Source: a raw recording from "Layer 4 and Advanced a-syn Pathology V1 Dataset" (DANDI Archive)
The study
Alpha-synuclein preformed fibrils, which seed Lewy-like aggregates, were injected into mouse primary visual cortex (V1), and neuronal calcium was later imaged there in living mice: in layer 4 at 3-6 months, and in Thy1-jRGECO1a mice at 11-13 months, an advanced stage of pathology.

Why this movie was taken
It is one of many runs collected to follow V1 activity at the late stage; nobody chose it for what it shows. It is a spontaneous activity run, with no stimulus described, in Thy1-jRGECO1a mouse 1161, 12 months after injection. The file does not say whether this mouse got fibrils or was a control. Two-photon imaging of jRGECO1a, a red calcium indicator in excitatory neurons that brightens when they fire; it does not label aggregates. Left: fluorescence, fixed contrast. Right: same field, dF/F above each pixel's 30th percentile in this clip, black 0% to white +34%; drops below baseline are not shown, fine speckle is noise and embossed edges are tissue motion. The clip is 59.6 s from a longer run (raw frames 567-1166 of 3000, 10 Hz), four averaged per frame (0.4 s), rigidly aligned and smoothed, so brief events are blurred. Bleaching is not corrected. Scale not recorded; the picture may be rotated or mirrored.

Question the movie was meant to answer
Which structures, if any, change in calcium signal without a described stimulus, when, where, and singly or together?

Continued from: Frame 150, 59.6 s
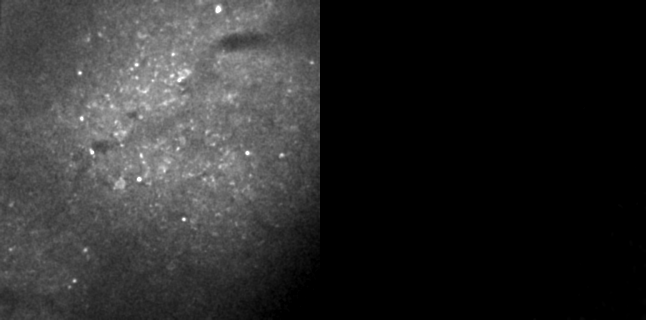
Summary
Excitatory neurons in this living visual cortex carry jRGECO1a, which brightens when spikes admit calcium and fades as pumps and buffers remove it. Without a described stimulus, recurrent cortical and thalamic input probably drives them. Three somata were already high at 0.0 s and faded within about 2 s. After that, scattered soma-sized sites rose and fell, usually lasting 0.8 to 2.4 s at half height, with the shorter ones limited by frame averaging. About half of 62 tracked sites lit more than once, and several were ring-shaped somata brightening in place beside unchanging puncta. Neighbours often took turns (32.4 to 33.6 s, 41.6 to 42.8 s), but groups also overlapped: at 13.2 to 14.8 s, an arc of about five at 41.6 s, about five within 0.4 s at 44.4 and 50.4 s, and two separated somata at 58.4 s. The diffuse neuropil level swung between about 12% above and 11% below baseline, with its deepest lulls at 34.4, 46.4 and 59.6 s. Puncta and vessels barely changed with these swings, so shared neuropil calcium is a likelier cause than a change of focus or brightness.

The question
Largely yes. Scattered somata, and smaller sites that may be neurites, change signal throughout the clip, some alone and some together. The best evidence for independent activity is sites that rise while the neuropil is at or below baseline: 5.2, 32.4, 38.4 and 42.4 s. Isolated peaks at 8.4 and 56.4 s also stand out. The best evidence for joint activity is that the number of active sites varies more than independently shuffled traces allow, and that it follows the neuropil level (correlation about 0.6, shuffled range within 0.25). Groups at 44.4 and 50.4 s peak together while the neuropil is low. Coordination is therefore real but loose. The cause of the field-wide swings is not proven, because arousal was not recorded, and blood absorption or very small depth shifts could still contribute. Three other movies, one from this mouse and two from others, show similar swings and coupling, but all treatments are unknown, so nothing can be concluded about pathology.

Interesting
1. One soma flared at 9.6, 14.4, 18.4, 40.0 and 58.4 s, each time with the neuropil high, while a soma of the neighbouring trio fired at 22.4, 32.4, 44.4 and 50.4 s with little regard to it. Neurons may differ in how tightly they follow the population. Confidence is moderate for these two cells; longer recordings with pupil and running measured would test it. Sites at 26.8 and 50.4 s rose before the neuropil, but on average cell activity coincided with it or followed it by up to 0.4 s, so I would not claim that cells lead it.

2. The mid-field soma beside an elongated punctum lit six times (6.8, 12.4, 28.8, 44.4, 48.4 and 51.6 s) while the punctum stayed put. It probably bursts repeatedly. Faster imaging, without averaging frames, would show whether each event is one burst or several.

3. Many bright puncta persist through 59.6 s and barely follow the field. Puncta of lysosomal jRGECO1a, with weaker responses than their surroundings, are known in mouse V1 (PMC4846379), and the sensor also accumulates in lysosomes in Thy1-jRGECO1a mice (PMC6181368). Lipofuscin is also possible in an aged cortex. I am fairly sure they mostly do not report spikes, but unsure of their identity. Spectral or lifetime imaging, then LAMP1 staining with age-matched, indicator-free controls, would help.

